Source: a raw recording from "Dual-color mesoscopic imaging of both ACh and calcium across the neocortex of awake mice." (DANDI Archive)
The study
The authors image acetylcholine (ACh) and calcium together across the dorsal neocortex of awake, head-fixed mice on a wheel, while recording running, pupil and face, to ask how ACh release varies over space and time and relates to behavioural state and cortical activity.

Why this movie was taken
It is one excerpt of many sessions (spontaneous, drifting gratings or air puffs), not chosen for what it shows. Adult C57BL/6J mouse grabAM07, neonatally injected with AAVs, imaged through the intact skull. Left panel: ACh3.0 (extracellular ACh). Right panel: simultaneous jRCaMP1b (neuronal calcium). Both hemispheres, anterior up; midline and surroundings masked black; may be rotated or mirrored. Grey is haemodynamically corrected dF/F, brighter is higher: ACh -1.1 to +1.3%, calcium -1.9 to +2.7%. 200 frames, 0 to 59.7 s, about 0.3 s apart, each averaging 3 original frames; median-filtered and smoothed; single cells not resolved; no added motion or bleaching correction. Scale not recorded. A 200 ms air puff to the back fur came at 14.9-15.1 s; locomotion was scored at 14.8-23.0 s and 25.6-30.1 s.

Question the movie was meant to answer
Do the ACh and calcium signals change around the puff and locomotion, where and when, and do the two panels behave alike?

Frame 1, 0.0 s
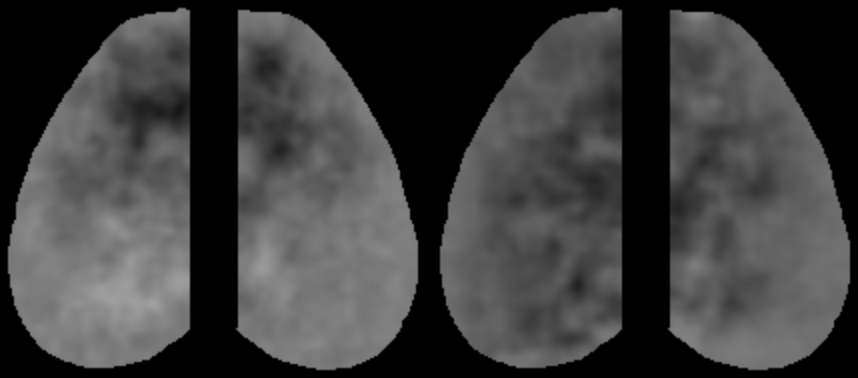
The dorsal neocortex of this awake mouse receives acetylcholine from long-range axons of basal forebrain neurons, supplemented by some local cholinergic interneurons. ACh3.0, a sensor built on a muscarinic receptor, reports transmitter reaching the extracellular space. jRCaMP1b reports calcium entering neurons as they fire, pooled here over many cell bodies and their processes. In other work, cholinergic neurons become more active with arousal and running, and the released ACh shifts cortical circuits towards a desynchronised, more responsive state through muscarinic and nicotinic receptors. The air puff will test whether a sudden arousing touch, and the running scored around it, recruit this release everywhere or only in certain areas, and whether local neuronal activity follows it.

The animal is not yet scored as running, and the cortex is in a low-to-moderate state that already varies by region. ACh is lowest in the anteromedial, probably secondary motor, cortex of both hemispheres and slightly higher in posteromedial cortex. This bilateral pattern fits shared cholinergic input, though one frame cannot show whether frontal ACh is falling or recovering. Calcium is mostly below baseline in patches through medial and central cortex, and nearer baseline laterally. Its low areas only partly match those of ACh, so release and local activity are not simple copies of each other.

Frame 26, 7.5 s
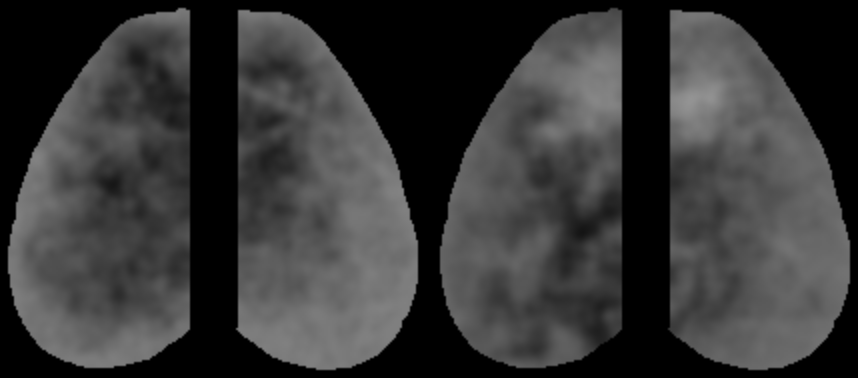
While the mouse is still not scored as running, cholinergic tone mostly falls further, which probably means that basal forebrain axons are releasing less ACh while acetylcholinesterase keeps clearing it. Frontal ACh deepens in both hemispheres by 0.6 s and stays low for about six seconds. The posteromedial elevation is gone by 0.9 s and returns only briefly near 3 s. Low ACh reaches back through central cortex, more in one hemisphere.

A pulse breaks this decline at 6.6 s. Within one 0.3 s step ACh3.0 rises by about 0.9% in medial-central cortex of both hemispheres and spreads into posterior cortex, while the frontal trough only partly fills. Most of the pulse is lost by 6.9 s and low tone is back at 7.5 s. A small twitch could have driven it, since cholinergic axons respond to whisker movements in resting mice (PMC10238096); none is reported here.

Local neuronal activity takes its own course. Medial-central calcium is lowest near 3.6 s, then partly recovers and barely changes during the pulse. Anteromedial calcium rises from about 5 s into an uneven bilateral patch over low ACh, so neither signal needs the other. Frontal neurons are probably recruited together through callosal or shared thalamic input.

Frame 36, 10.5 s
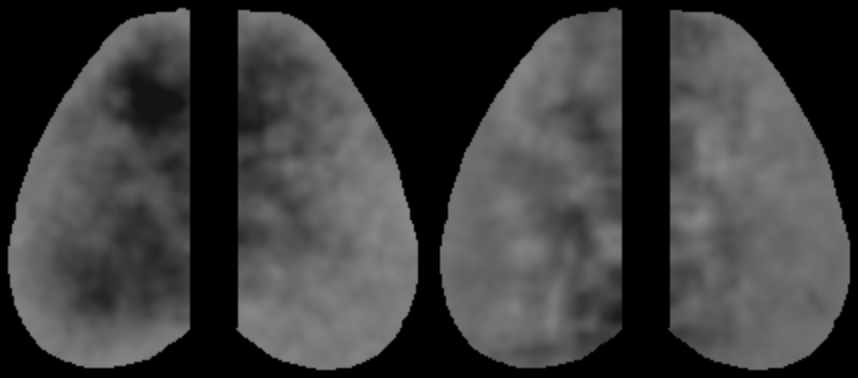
The frontal neurons' shared burst ends here, and frontal ACh is back in the trough that the 6.6 s pulse had only interrupted. Still without scored running, the anteromedial calcium patch holds to about 8.1 s, weakens, and is gone by 9.0 s in both hemispheres. Medial-central calcium meanwhile recovers unevenly, leaving a more uniform map, so the bout was a few seconds of regional activity, not a lasting change of state.

Anteromedial ACh again reaches the bottom of the display range in both hemispheres by 9.6-9.9 s, about as low as before the pulse, though the floor hides its true minimum. By 10.5 s that deepest trough remains in only one hemisphere, which also has low ACh in its posterior cortex. Axons supplying these areas are probably releasing less while cholinesterase clears the rest. The asymmetry could mean uneven release, or uneven expression of the sensor. The frontal trough was already present before the calcium burst began near 5 s, so blood flow following that burst cannot be its main cause, though it could deepen it.

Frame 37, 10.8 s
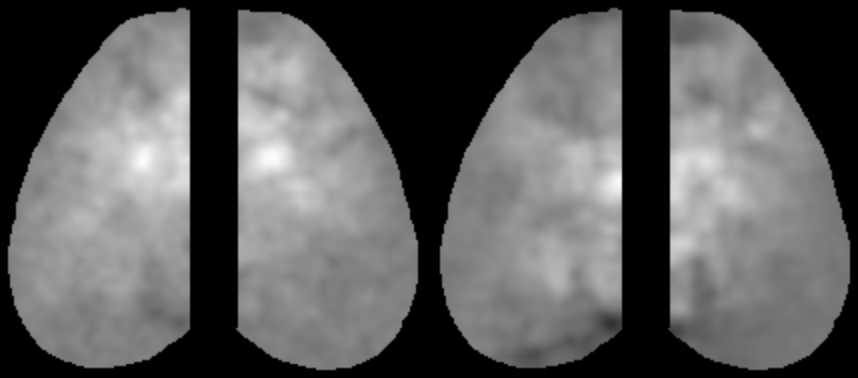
Basal forebrain axons probably release a synchronous pulse of ACh again, more than 4 s before the puff and without scored running. Within one 0.3 s step, ACh3.0 rises by more than 1% in medial cortex, erasing the asymmetric troughs. It peaks in two matched medial foci, probably in motor or adjoining hindlimb cortex, while posterior cortex rises less. Unlike the pulse at 6.6 s, this one fills the frontal trough. A rise this fast and symmetrical fits a shared arousal signal, perhaps a brief twitch or whisking bout too small to count as locomotion; the wheel record shows only a trace of movement in these seconds. It is faster than blood flow usually changes, but brain movement could add to a single-frame jump.

Neuronal calcium rises in the same step, mainly in medial-central cortex of both hemispheres, where it had been low, again unlike at 6.6 s. Its strongest activity lies closer to the midline and slightly behind the ACh foci, while frontal calcium rises about half as much and the posteromedial margin stays low. The two signals now share timing but only part of their map, so one frame cannot show which leads.

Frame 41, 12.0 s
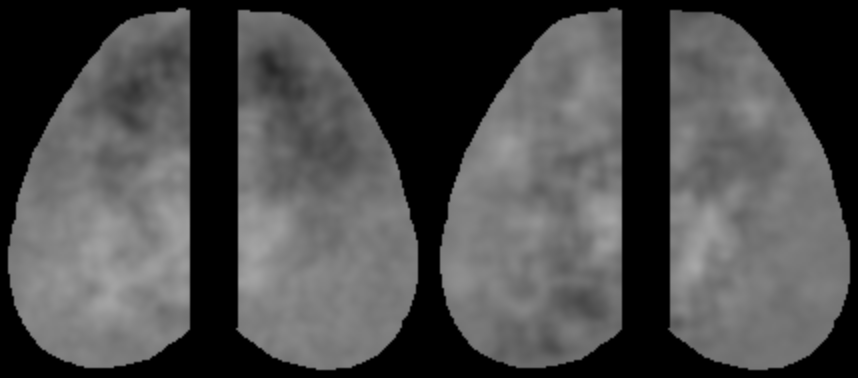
The ACh pulse proves brief: release probably stops within about half a second, and cholinesterase then clears the transmitter. ACh3.0 climbs further at 11.1 s, when the paired foci widen into a medial band from motor towards posterior cortex, reaching the top of the display range and spreading farther back and sideways in one hemisphere. Frontal cortex loses the signal first, at 11.4 s. By 12.0 s anteromedial ACh is back in a bilateral trough, while posteromedial cortex keeps a modest elevation, so the low frontal tone was only interrupted.

Medial calcium stays high through 11.1 s and fades by 11.7 s, leaving weak posteromedial patches. The two signals rise together, but ACh holds its medial strength slightly longer and its frontal fall has no calcium counterpart. Elevation over three frames makes a one-frame motion jump less likely, although the steep fall at 11.7 s, fast for sensor unbinding, leaves room for movement or imperfect blood-flow correction.

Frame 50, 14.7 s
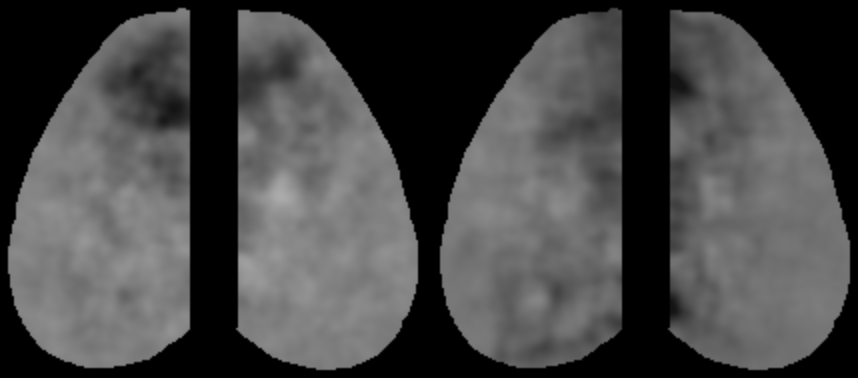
Basal forebrain axons keep frontal cholinergic tone low up to the puff, while the rest of the cortex settles at a moderate level. ACh3.0 stays in a bilateral anteromedial trough, deeper in one hemisphere. Central and posterior ACh dips from 12.6 to 13.2 s, then recovers by 13.8-14.4 s. Because the frontal trough outlasts the earlier calcium burst by several seconds, delayed blood flow from that burst alone is a weaker explanation.

Medial-central neurons fire in a short bout, strongest in one hemisphere, from 12.9 to 13.8 s. A small ACh elevation overlaps it at 12.9 and 13.8 s, suggesting local coupling or a shared optical effect. Calcium then falls along frontal and medial cortex in both hemispheres, so frontal cortex is now low in both signals. The sharpest lows hug the midline, where large veins could contribute.

Neither signal shows a widespread rise just before scored running begins, giving an uneven baseline for the puff.

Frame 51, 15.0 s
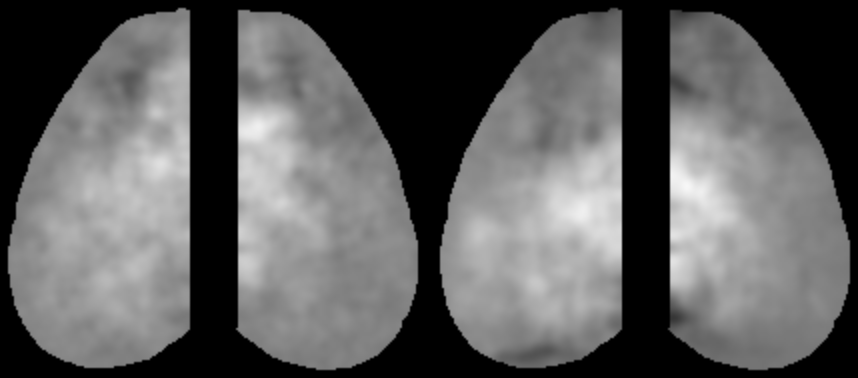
The puff and the start of scored running fall within this frame, and medial cortex responds in both signals within one 0.3 s step. Medial-central neurons in both hemispheres probably fire strongly as touch from the back reaches trunk and hindlimb somatosensory cortex through the thalamus, with motor and retrosplenial activity from the startle or first steps added. Their calcium goes from low to near the top of the range, while frontal calcium stays low and lateral cortex rises less.

Basal forebrain axons probably release ACh at the same time. ACh3.0 rises in a medial band from motor cortex backwards, stronger in one hemisphere, and largely fills the frontal trough. The strongest ACh again lies farther forward than the strongest calcium, as at 10.8 s, so the puff seems to recruit a pattern the cortex also produces spontaneously.

Touch and running cannot be separated here, nor which signal leads; a startle could also add brain movement, especially beside midline vessels.

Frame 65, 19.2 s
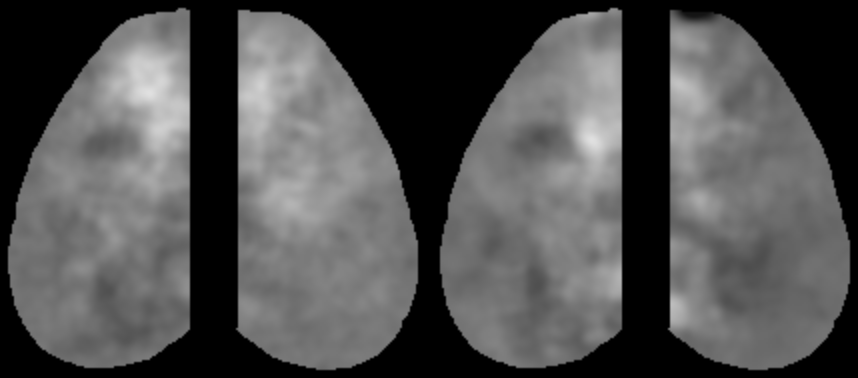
The startle-like start of running draws a short, strong ACh pulse from basal forebrain axons, and a lower but still raised tone follows. ACh3.0 reaches the top of its range at 15.3-15.6 s in paired anteromedial motor foci, with a wider elevation behind them, and drops steeply by 16.2 s. It then stays mostly 0.2-0.6% above baseline in motor and medial-central cortex to 18.6 s, well above the pre-puff level, which fits cholinergic axons that stay active during walking in other work (PMC5105162).

Medial-central neurons also reach the top of the range at 15.3 s, into posterior cortex and most widely in one hemisphere. Their calcium dips at 15.9 s, surges again from 16.2 to 17.4 s, joined briefly by frontal cortex, and fades between 17.7 and 19.2 s. The first peak probably combines touch and startle, the second stepping and sensory feedback, since the wheel turns fastest in these seconds. Calcium fades while running is still scored, so firing does not simply follow its duration.

At 19.2 s anteromedial ACh is raised where the pre-puff trough lay, and small medial frontal calcium patches remain, while posterior cortex is low. Matching dark arcs and a lateral frontal patch in both panels suggest vessel or movement effects.

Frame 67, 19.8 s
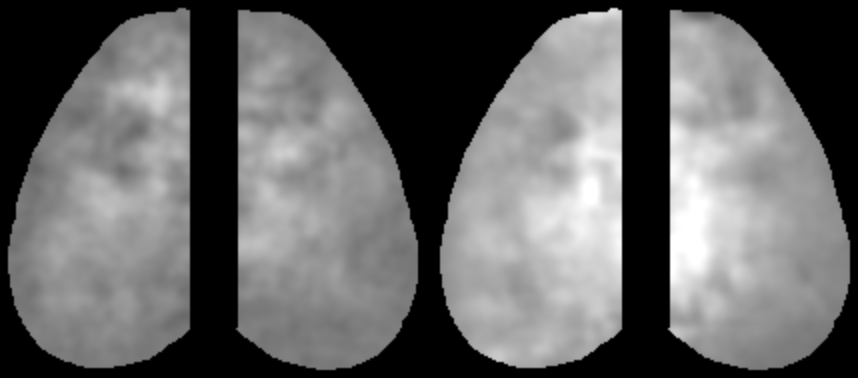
Medial-central neurons fire in another strong burst, about 5 s after the puff and with running still scored, so this one needs no new touch to the back. Calcium first rises along the midline strip at 19.5 s, then by 19.8 s reaches the top of the range in both hemispheres, from motor-hindlimb cortex back towards retrosplenial cortex, with a weaker rise in frontal cortex. It spreads farther laterally and posteriorly in one hemisphere, the side that also responded more widely after the puff. A change of speed or gait, or a fresh body movement, probably drives it.

Basal forebrain axons do not match it with a comparable pulse. Anteromedial ACh fades as the burst builds, while central and posterior ACh rises only slightly. Unlike at 10.8 and 15.0 s, strong local activity therefore occurs without widespread strong ACh release, although a delayed ACh rise remains possible. A rim of calcium signal at the frontal edge brightens over the same frames, so some brain displacement cannot be excluded, especially near that edge.

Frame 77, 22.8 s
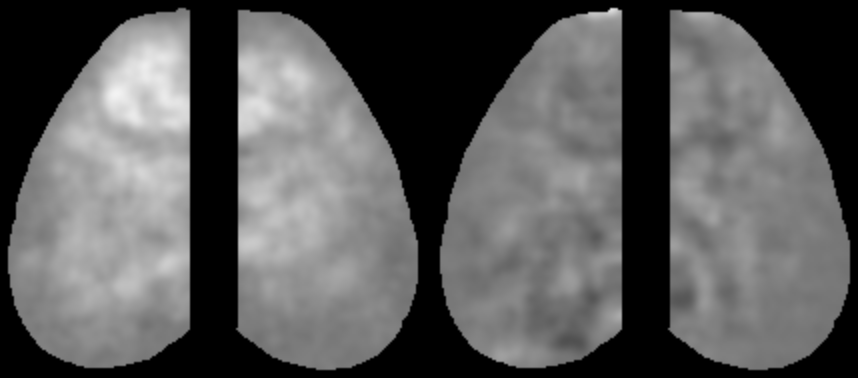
Basal forebrain axons probably answer the burst with a gradual ACh rise that becomes concentrated in frontal cortex. From 19.8 to 20.4 s ACh3.0 rises over much of both hemispheres, and at 20.7 s, almost a second after the calcium peak, it reaches the top of its range in one anteromedial focus. Medial-central ACh keeps climbing to a peak near 22.2 s, when anteromedial ACh brightens again beside the midline after an uneven dip. By 22.8 s it fills anteromedial, probably motor, cortex in both hemispheres, more strongly in one. Repeated release may be sustaining frontal tone through running, where the pre-puff trough lay.

Medial-central neurons instead quieten abruptly by 20.4 s, recover to about half the burst in a second, bilateral rise at 21.6-22.2 s, and are low again by 22.8 s, just before scored running ends. Frontal calcium is low beneath high ACh at 20.4 and 22.8 s, so neuromodulatory tone and local firing are separated here. The steep calcium fall exceeds the roughly 0.5 s half-decay of jRCaMP1b in mouse visual cortex (PMC4846379), leaving room for movement or imperfect blood-flow correction.

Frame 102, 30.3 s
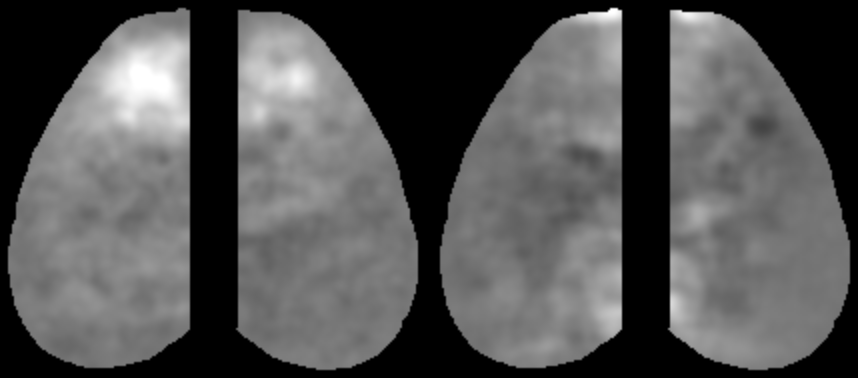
Basal forebrain axons keep frontal cortex supplied with ACh through the pause and add a broad pulse as the mouse starts running again, with no new puff. After the first run, paired anteromedial foci stay high, peaking at 24.0 s and dipping only near 25 s, over near-baseline calcium. At 25.8 s, as running restarts, both signals step up together within 0.3 s: ACh3.0 rises from motor to posterior cortex, and medial-central calcium jumps by about 1.5%, peaking at 26.1 s with its strongest focus in posterior cortex of one hemisphere.

The broad ACh rise fades by 27.6-27.9 s and returns weakly at 29.1 s, but the anteromedial foci remain and are strongest again now, just after the stop. Frontal tone thus outlasts each run, and since the pupil stays wide throughout, continued arousal may sustain it; delayed blood-flow error remains possible.

Medial-central neurons fall silent mid-run at 27.6 s, then fire in a second bout from 28.2 to 29.7 s with little central ACh. Now retrosplenial neurons beside the midline and a weak frontal strip stay active, though midline veins and a bright frontal rim could contribute.

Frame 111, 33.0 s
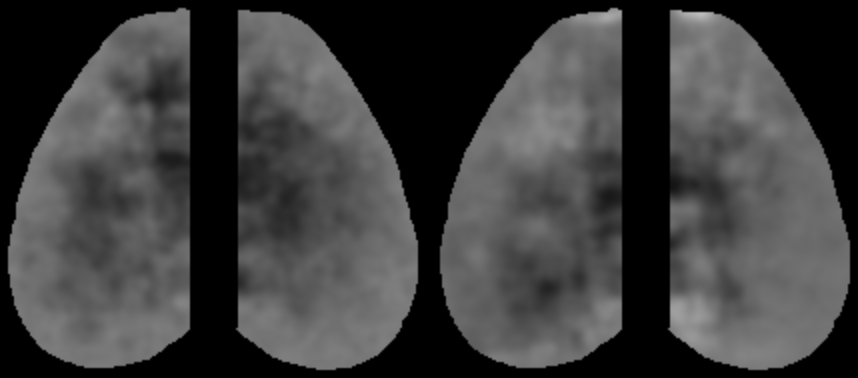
Basal forebrain axons probably withdraw ACh from frontal cortex once running has stopped, tapering release instead of ending it at once. The paired anteromedial ACh3.0 foci weaken over about 1.5 s, much more slowly than after the pulse at 10.8 s, and are faint by 32.1 s. The fall then overshoots: by 33.0 s low ACh extends from medial motor into central cortex of both hemispheres, while lateral and far posterior cortex stay nearer baseline. This resembles the pre-puff trough but reaches farther back, as if arousal were dropping with rest.

Neurons quieten earlier and elsewhere. Most of the retrosplenial activity is lost by 31.2 s, leaving a posterior margin, while posterior calcium sinks in one hemisphere, deepest near 32.1 s. A weaker ACh dip overlaps it. By 33.0 s that calcium low has partly eased, and the deepest lows lie in central cortex beside the midline. Reduced sensory and motor drive could explain this, but the overlapping lows could also include poorly corrected blood volume after running.

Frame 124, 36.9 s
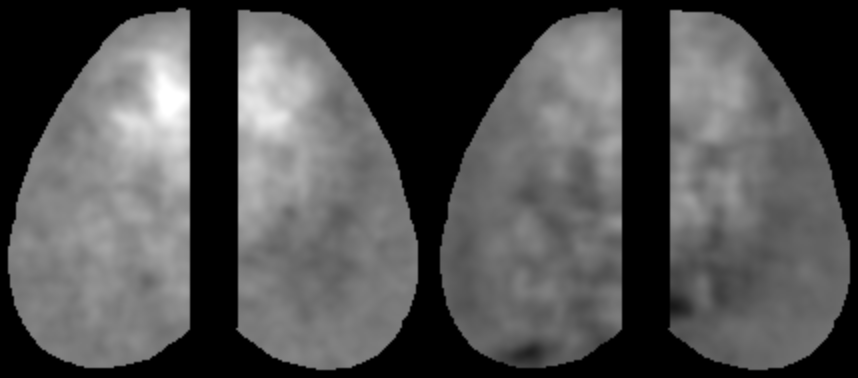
Basal forebrain axons probably fire a fresh ACh pulse into frontal cortex almost 7 s after the last scored run ended, so a micro-arousal, whisk or twitch may suffice; the wheel registers slight movement around this time. The previous low tone first retreats: central and posterior ACh3.0 recovers by 33.9 s, while the anteromedial trough deepens in one hemisphere, eases, and survives at 36.3 s mainly as a small focus there. A first rise at 36.6 s becomes, by 36.9 s, paired anteromedial foci near the top of the range, with a weaker rise behind. Slow clearance after running cannot explain foci that reappear from a trough.

Neurons had meanwhile quietened. From 34.5 s calcium sinks across medial and central cortex, frontal calcium recovers briefly at 35.4-35.7 s, and at 36.0 s much of medial cortex reaches the bottom of the range while most ACh stays moderate, so this lull needs no matching ACh loss. Calcium then rebounds with the ACh pulse, to moderate levels in frontal and medial cortex, leaving posterior lows. No strong frontal calcium burst precedes the pulse, which weakens delayed blood flow as its cause; movement remains possible.

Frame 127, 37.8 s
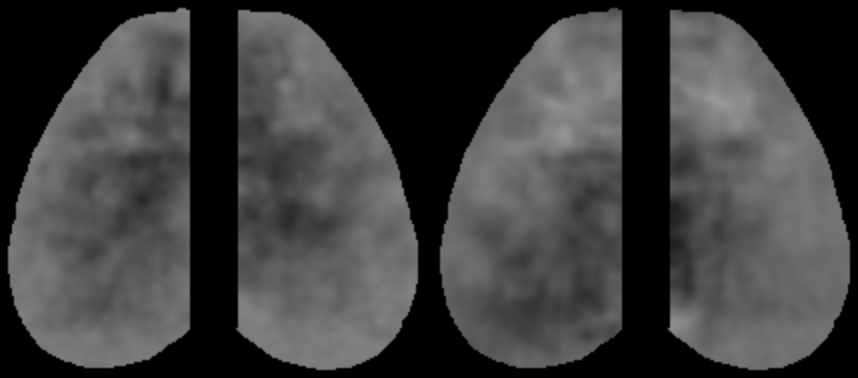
Basal forebrain axons deliver only a brief pulse, and cholinesterase probably clears the ACh as soon as release slows. The paired anteromedial ACh3.0 foci weaken by 37.2 s and are gone by 37.5 s, faster than the taper after running. Central cortex loses ACh first, with bilateral low patches at 37.2 s while frontal foci persist. By 37.8 s, low tone joins central to anteromedial cortex in both hemispheres, so the pulse only interrupted the resting trough. Such a rapid loss is steep for sensor unbinding, and the undershoot could include delayed blood-volume error.

Frontal neurons keep their moderate activity as ACh falls beneath them, so their firing does not need continued high tone. Medial-central neurons quieten again from 37.5 s, leaving a fairly sharp front-to-back divide by 37.8 s. Their low calcium reaches far into posterior cortex in one hemisphere but stays near the midline in the other. Both signals are now low centrally, perhaps through reduced arousal or shared optical error, yet they differ frontally.

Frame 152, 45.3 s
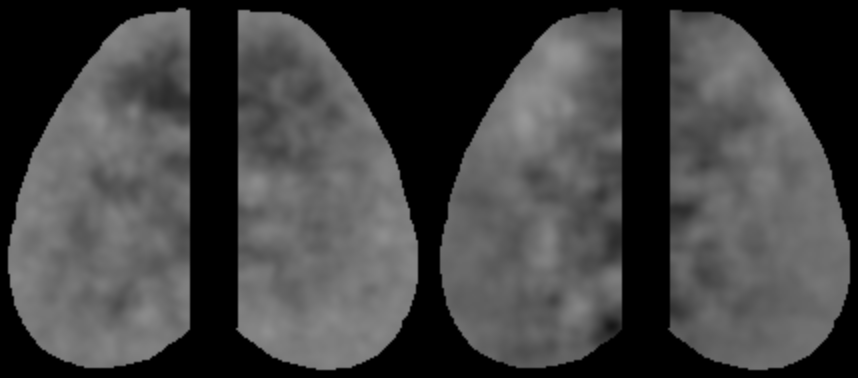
Cortical neurons sink together into a second resting lull, about as deep as the one at 36.0 s but longer and including frontal cortex. Medial calcium first recovers partly, with a focal rise at 39.0 s in one hemisphere, probably in sensorimotor cortex, and a smaller ACh3.0 rise overlapping it, through local coupling or shared optical error. By 39.9 s calcium has dropped, most steeply in frontal cortex, so the activity noted at 37.8 s was short-lived. Medial-central and posterior calcium stays low to about 42.3 s, reaching the bottom of the range at 41.4 and 42.0 s. Reduced shared thalamic and recurrent drive could explain this, though blood-volume error could deepen it beside midline veins.

Basal forebrain axons do not restore ACh steadily. Central and posterior tone recovers briefly at 40.8 s, sinks to 43.8 s, then rises in a small bilateral pulse centred at 44.4 s, fading by 45.3 s and leaving the frontal trough in place. Calcium recovers gradually from 42.9 s and jumps medially with that pulse, so release may have helped the rebound without starting it. By 45.0-45.3 s frontolateral neurons are most active in one hemisphere.

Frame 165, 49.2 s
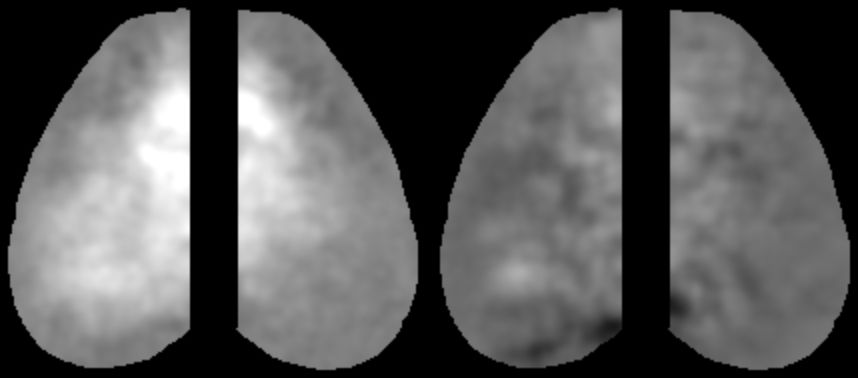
Basal forebrain axons probably release one of the broadest ACh pulses so far, about 19 s after the last scored run, so neither puff nor scored locomotion is needed. First, cholinergic tone sinks: from 45.9 s low ACh3.0 covers anteromedial cortex bilaterally and extends far back in one hemisphere, deepest at 47.7 s. It partly recovers by 48.0 s, but a frontal trough persists at 48.6 s. Within the next 0.6 s, ACh saturates the display in paired medial motor foci and rises strongly into posterior cortex of the hemisphere that had the deeper low. That side has given the larger posterior ACh changes all along, so uneven expression or optics may explain the asymmetry. A brief unscored movement or arousal could trigger the pulse.

Neurons behave differently. At 47.7 s frontal and frontolateral neurons of both hemispheres become active for a single frame, over the lowest ACh, perhaps with an orofacial movement. During the pulse itself, medial calcium rises only to about baseline, far below the bursts at 10.8 and 15.0 s, with a weak posterior patch already present at 48.6 s. Strong release therefore need not accompany strong local firing, though calcium could still follow. This mismatch weakens shared movement as the sole cause.

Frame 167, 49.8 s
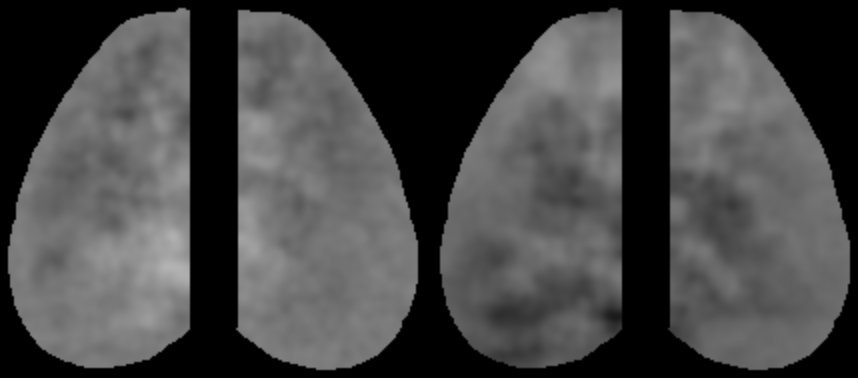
Basal forebrain axons probably stop this broad release almost at once, leaving cholinesterase to clear the ACh. ACh3.0 loses most of its elevation in one 0.3 s step, leaving a modest medial band and a small motor focus at 49.5 s. By 49.8 s frontal cortex is patchy and slightly low, while posteromedial cortex stays mildly raised, mainly in one hemisphere. As at 12.0 s, frontal cortex loses the signal before posteromedial cortex. The fall looks too steep for sensor unbinding alone, so movement or imperfect blood-flow correction may have inflated the pulse. Because haemoglobin absorbs ACh3.0's green light more strongly, an error could affect mainly this panel, so the earlier mismatch is weaker evidence against artefact than I suggested.

Neurons do not follow with a delayed burst. Medial-central calcium sinks in both hemispheres, and the posterior patch fades into a low, perhaps as shared excitatory drive wanes. Frontal calcium stays moderate, so the two signals again diverge by region.

